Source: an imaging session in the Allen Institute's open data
# Motor cortex acquires a well-timed burst, and the spout keeps coming after the burst is gone

In this session, the upper layers of a mouse's motor cortex controlled a water spout. Within about ten minutes, the time needed to bring the spout within reach fell from eight seconds to little more than one. It would be natural to conclude that the right neurons had learned to fire. But in the last two minutes the mouse ignored most of the water, the learned activity had disappeared, and the spout still arrived in 1.3 seconds.

Two things had happened together. The cortex had acquired a precisely timed response: a burst across nearly the whole imaged field, which started as the trial opened and stopped when the spout came. Bursts coincided with a shift of the brain of about 5 micrometres, so they probably belonged to a forceful body movement. Meanwhile the tissue grew slowly brighter, until brightness alone could drive the spout. Beneath both changes, the neurons that could be followed individually kept producing calcium transients at much the same low rate.

## The circuit and the task

Layer 2/3 of primary motor cortex is a network of interconnected excitatory and inhibitory neurons. It combines input from sensory cortex, frontal cortex and thalamus, and passes the result to the deeper cells that command movement. A brain-computer interface gives this network an artificial output, so that the experimenter knows which activity earns reward. In the published single-neuron version of this task, mice raise the activity of one chosen cell within tens of trials while most of its neighbours change little (Daie and colleagues, bioRxiv, 2026).

Here, an eleven-month-old female mouse expressed the calcium indicator jGCaMP8s in excitatory neurons. A two-photon microscope followed 239 outlined cells at 19 frames per second, 125 micrometres deep, near the top of layer 2/3. Each outline collects light from its cell and also from the neuropil, the surrounding mesh of axons and dendrites. Four minutes of rest were followed by 120 trials in 16 minutes.

Each trial began with the spout withdrawing, and a tone followed a quarter of a second later. The cortex then had ten seconds to bring the spout back, which took nine or ten steps. A lick at the returned spout released water, and the next trial usually began about four seconds later. No pupil, eye or limb measurements were available, so licking and brain motion are the only evidence about what the body did. How much training the mouse had already received is unknown.

## 1. The whole population held the controls

The session is catalogued as single-neuron conditioning, but no single neuron was in charge. All 239 cells were selected for control, and a weighted sum of their fluorescence predicted whether the rig's control signal was on or off in 89% of held-out frames. The best single cell managed 80%, and always guessing "off" would have scored 62%. The recovered weights were spread widely, about half positive and half negative, and no cell carried more than 3% of the total. The rig responded within about a tenth of a second, and its recorded threshold never changed.

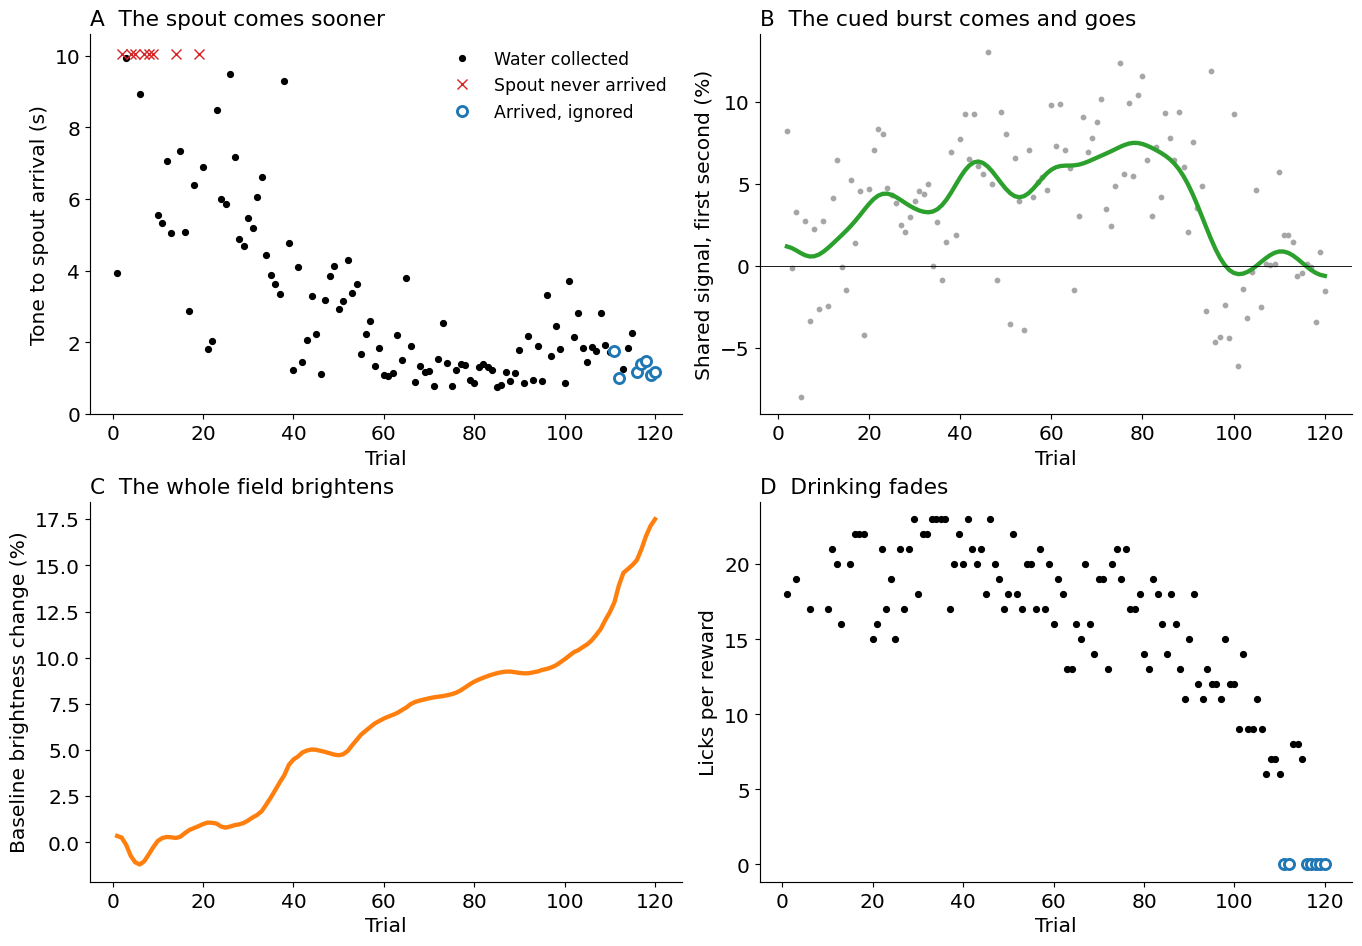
Performance improved quickly (panel A). The spout arrived on 12 of the first 20 trials and on all of the next 100. Its median travel time was 8.1 seconds in trials 1–20 (counting failures as ten seconds), 5.0 seconds in trials 21–40 and 1.2 seconds in trials 61–90, the period called peak skill below.

A readout of this kind offers the circuit two routes to reward. It can raise the positively weighted cells and quieten the others. Or, because the weights did not quite cancel, it can raise everything at once. The other three panels show what accompanied success: a collective response that came and went, a baseline that kept climbing, and a fading interest in water.

## 2. The burst moved to the start of the trial

The spout was brought in by bursts that involved almost the entire field. In the last 0.8 seconds before it arrived, 205 of the 239 cells were reliably brighter than during the drinking that followed, and the average difference across all cells was about 10%. The part of this fluorescence common to all cells, after allowing for sideways brain motion, is called the shared signal here.

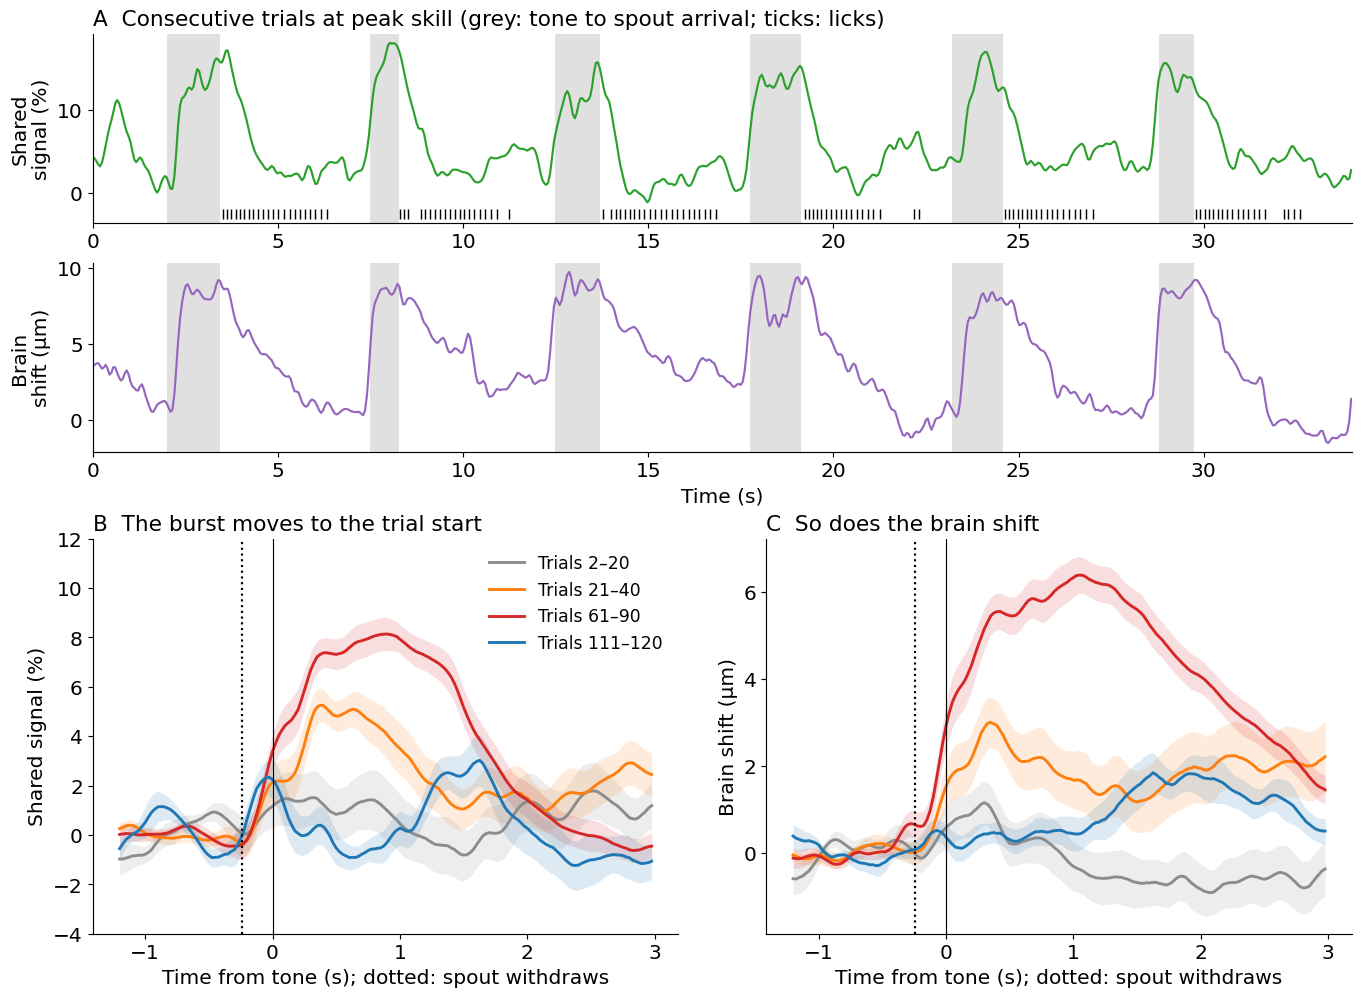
The circuit could produce such bursts from the outset. The burst that completed a trial measured 11% in early successes and 9.5% at peak skill, so it did not grow. What changed was its timing. Early bursts came at scattered moments, often many seconds into a trial. Later ones came at once.

In the first second after the tone, the shared signal rose above its pre-trial level by 1.2% in trials 2–20, by 4.1% in trials 21–40 and by 6.8% at peak skill (early against peak, p < 0.001). Randomly displaced trial times never gave more than 3.1% in a thousand tries. Part of this growth came from a quieter wait: a burst came just before 7 of the 19 early trials but only 3 of the 30 at peak skill. At peak skill the rise began about 0.1 seconds after the spout started to withdraw, before the tone had sounded. The trigger was therefore probably the sound or feel of the departing spout.

The cells did not visibly sort themselves by their usefulness. Between the early trials and peak skill, the response at trial start grew by 7.5 percentage points in cells that pushed the spout forward and by 6.7 points in cells that held it back. A cell's growth was unrelated to its weight (correlation 0.06). This differs from the sparse changes reported when one neuron is in control, although neuropil and motion could hide small selective changes here.

The simplest mechanism is that reward linked an existing action to the first sign of a new trial. That would require no fine adjustment among these particular cells, and the link could have formed elsewhere, for instance in frontal cortex or the basal ganglia. The recording cannot locate it.

## 3. Bursts came with a brain shift and ended when the spout arrived

The brain moved with about nine in ten bursts. In the first second after the tone, the tissue slid sideways by 0.5 micrometres in early trials and by 5.2 micrometres at peak skill. Trial by trial, the size of the shift tracked the size of the shared signal (correlation 0.87 with the shift inferred from fluorescence, 0.69 with the microscope's sparser readings). The movement was thus learned along with the burst. Running is known to displace the brain of a head-fixed mouse by several micrometres in depth (Ryan and colleagues, Journal of Physiology, 2020). A push or brace against the holding tube is a plausible cause here, though that is a guess.

The burst ended when the goal was reached. The shared signal fell halfway within 0.38 seconds of the spout's arrival on fast trials and within 0.50 seconds on slow ones, although the slow trials had lasted several times longer. The tissue relaxed more gradually, taking about 0.8 seconds to return halfway. The first lick typically came 0.08 seconds after arrival, so the spout, the lick and the water cannot be separated as the stop signal.

Licking did not sustain the shared signal. One to two seconds into drinking, with the tongue still making almost six contacts per second, the signal lay 2.1% below its level before the trial. This fits a region concerned with the limbs or trunk, whose activity drops when the animal stops straining and drinks. The dip could reflect lost excitation, inhibition or light absorbed by increased blood flow.

## 4. Motion created most of the differences between cells

At face value, the population was diverse. A few cells brightened by 35–60% during the burst, and 14 were reliably suppressed, by as much as 20%. Such a pattern would usually be read as a strongly driven ensemble inhibiting its rivals.

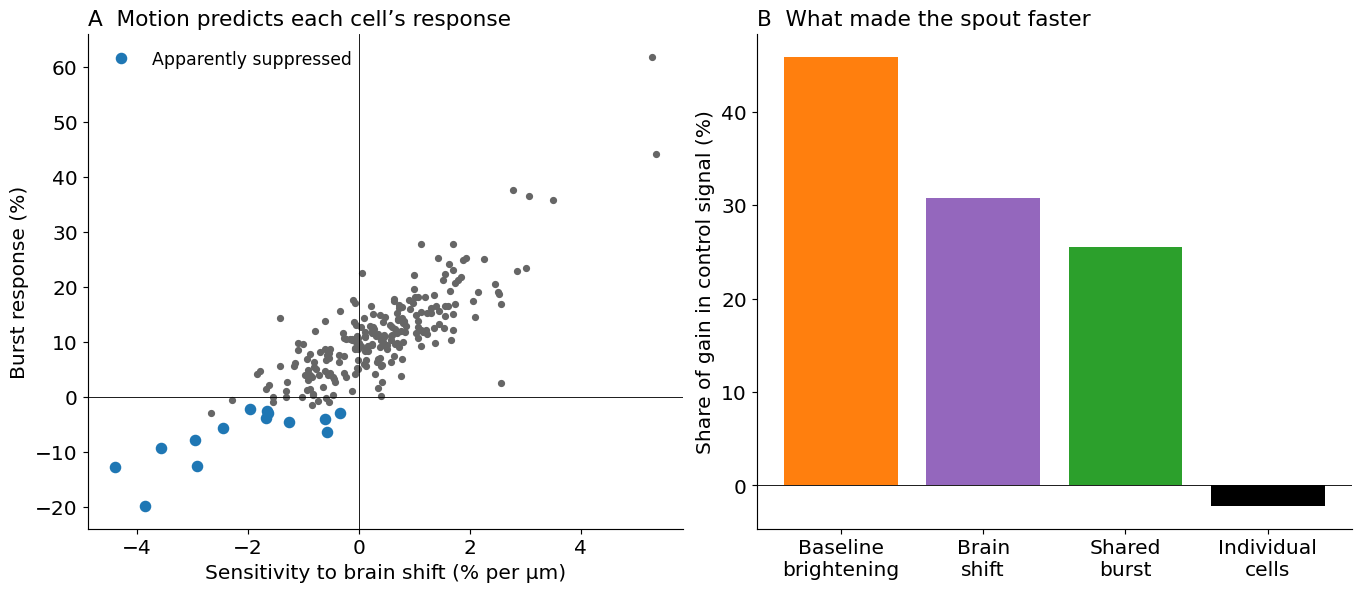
The microscope supplied a test. About once a second it moved the cell outlines to catch up with the tissue. The instantaneous change in brightness at 832 of these corrections showed how sensitive each cell's signal was to displacement alone. That sensitivity predicted the cell's apparent burst response with a correlation of 0.84, accounting for 71% of the variation between cells (panel A). The same measurement taken one frame earlier or later predicted almost nothing.

All 14 suppressed cells lay where the shift would make them dimmer, and the strongest responders lay where it would make them brighter. The mechanism is geometric. A 5-micrometre shift is a large fraction of a cell body's width, and the correction lagged by about 0.7 seconds, so each burst briefly slid brighter or darker tissue under every outline. A few weakly sensitive cells may have been truly inhibited, but the session gives no good evidence for a suppressed class.

The shared burst survived this test. Among the 51 cells that were nearly insensitive to sideways motion, 50 still brightened reliably, by 10% on average. Changes in focal depth, only coarsely tracked, accounted for an estimated half a percentage point. The shared burst is therefore probably neural. Its uniformity suggests that much of it arose in the neuropil, where incoming axons and the dendrites of deeper neurons would be active during a large movement. It should not be taken to mean that 205 cell bodies fired.

## 5. A slow brightening supplied about half of the gain

Baseline fluorescence rose through the task. Relative to the first 20 trials, it was 2% higher in trials 21–40, 8% higher at peak skill and 16% higher in the last ten trials. Every one of the 239 cells brightened, roughly in proportion to its starting brightness. With a fixed threshold, this made the task steadily easier.

Between the early trials and peak skill, the control signal in the first second after the tone gained from three sources (panel B above). About 46% of the gain came from the baseline, 31% from brain displacement and 26% from the shared burst. Fast activity specific to individual cells contributed essentially nothing. These shares are estimates, because the weights had to be recovered and because burst and shift occurred together. Taking the brightness during drinking as the baseline moves about ten points from the burst to the baseline.

Brightening does not explain away the learning. In trials 21–40, the spout's modelled speed had risen from 1.0 to 1.7 steps per second, and it would have been 1.6 with the baseline held at its early level. At peak skill it was 7.1 steps per second and would still have been 3.8. In the last ten trials, however, holding the baseline fixed would have cut it from about 7 steps per second to 1.0, the speed at which the session began.

The cause of the brightening is unknown. The field was about 6% dimmer at the start of the task than at the end of rest, and it finished 4% brighter than at the start of rest. Blood absorbs light, and changes in vessel diameter alter two-photon signals even from a fluorescent protein that does not sense calcium (Yogesh and colleagues, eLife, 2025). Vessels that dilated with early arousal and narrowed as it faded could give this time course, although the population-wide effect reported there at the onset of running was only about 1%.

The tissue also moved slowly. While the mouse worked, the brain crept about 10 micrometres sideways from its resting position and stayed there between bursts. As the mouse gave up, the tissue slid 7 micrometres back and shifted about 3 micrometres in depth, just as the field brightened most steeply. A relaxing posture may therefore have contributed to the final rise. Optical drift or a slow change in resting calcium also remain possible.

## 6. The learned response faded before the mouse stopped drinking

After about trial 90, the burst lost its timing. It came promptly on 6 of trials 91–110, against 27 of the 30 at peak skill. The rise in the first second averaged 0.8%, down from 6.8%, and the brain shift averaged 1.4 micrometres, down from 5.2. These falls partly reflect bursts that again came before the trial opened; measured from the preceding drinking, the shared signal in the first second only halved. The mouse still collected all 20 rewards. Bursts still preceded the spout's arrival, but they came later and were smaller, at 6–8%. Travel time lengthened only to 1.9 seconds, because the raised baseline covered much of the loss.

Drinking was weakening too. The mouse made about 20 licks per reward through the first 60 trials and only 9 in trials 101–110. It then left the water uncollected on seven of the last ten trials, the final one of which was cut short. On those seven trials the spout arrived within 1.0 to 1.8 seconds with no burst before it. The control signal was by then on in 91% of scorable frames, against 15% at the start. Slow swings in the field's fluorescence shrank from 4.8% at peak skill to 1.9%, the same as at rest.

The cortex had not stopped registering the task. In the last ten trials, the spout's withdrawal still evoked a brief 2–3% rise in the shared signal, with less than a micrometre of brain shift. That rise died away within about half a second instead of growing into a burst, and a similar one followed the arrival of an ignored spout. This suggests two stages: a short sensory response to the spout, and a sustained motor response that depends on motivation. Satiety, fatigue and the declining need for effort could each have removed the second stage. All three would have developed together here.

## 7. Individual neurons stayed sparse, and one marked the start of drinking

With the shared signal and motion set aside, 36 of the 239 cells (15%) produced at least ten clear calcium transients of their own. This is a lower bound on the active fraction, because small events were lost in noise.

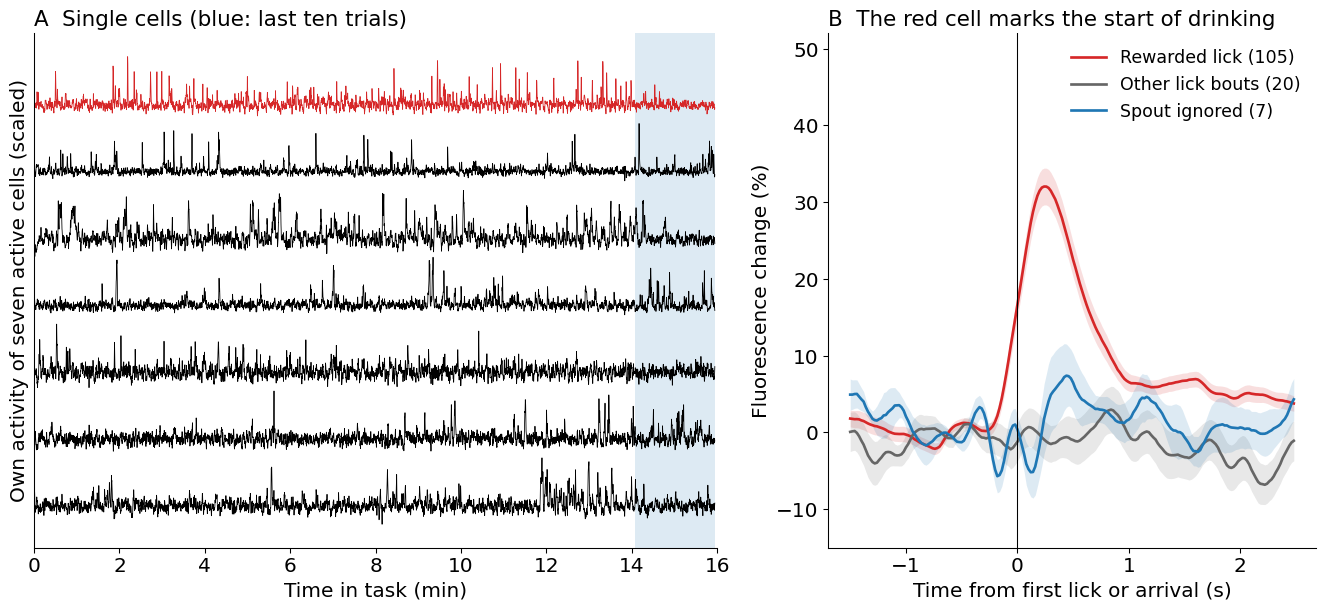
These neurons barely reflected the learning. They averaged 1.2 transients per minute at rest, 1.0 in the first 20 trials and 1.3 at peak skill. Leaving out the one cell described below, their rate was 1.3 per minute during bursts and 0.9 during drinking, a modest difference in the same direction as the shared signal. Firing that exactly followed the shared burst would have been missed by this measure.

Nor did they fall silent when the mouse gave up. Their rate was 1.6 per minute in the last ten trials, against 1.1 before. That is not good evidence of a rise, because only 19 of the 36 increased, and the difference vanished when smaller transients were counted.

One neuron stood out for its precision (red in the figure). Its fluorescence rose by an average of 31% around the rewarded lick, peaked about 0.3 seconds after contact and had largely subsided within a second, although licking continued. The change was positive on 95% of the 105 rewards. Brain motion predicted a small dimming at that moment, so it cannot explain the response. The same cell changed by less than 1% at 20 other lick bouts, and responded little when the spout arrived and was ignored. The next strongest cell responded about half as much.

This response showed no lasting adaptation. It measured 36% over the first fifth of rewards, dipped to about 20% in the second and was back at 37% in the last, even as success became certain and drinking waned. That argues against a signal of surprise or of the water's value. Because the rise began as the spout arrived, slightly before tongue contact, the cell more probably marks the switch from effort to drinking, or the touch of a spout that the mouse is about to use.

## What this session shows

In this one mouse, upper motor cortex came to answer the start of a trial with a broad burst, sustained it until the spout arrived, and abandoned it as motivation or need declined. The accompanying brain shift suggests that the animal solved the task with its body. There was no sign that the network singled out the cells that the interface favoured.

That does not contradict the selective learning found when one neuron controls the reward. A reasonable guess is that the circuit becomes selective only when broad solutions fail. Here a broad solution worked from the first trial, and by the end the spout needed no solution at all.

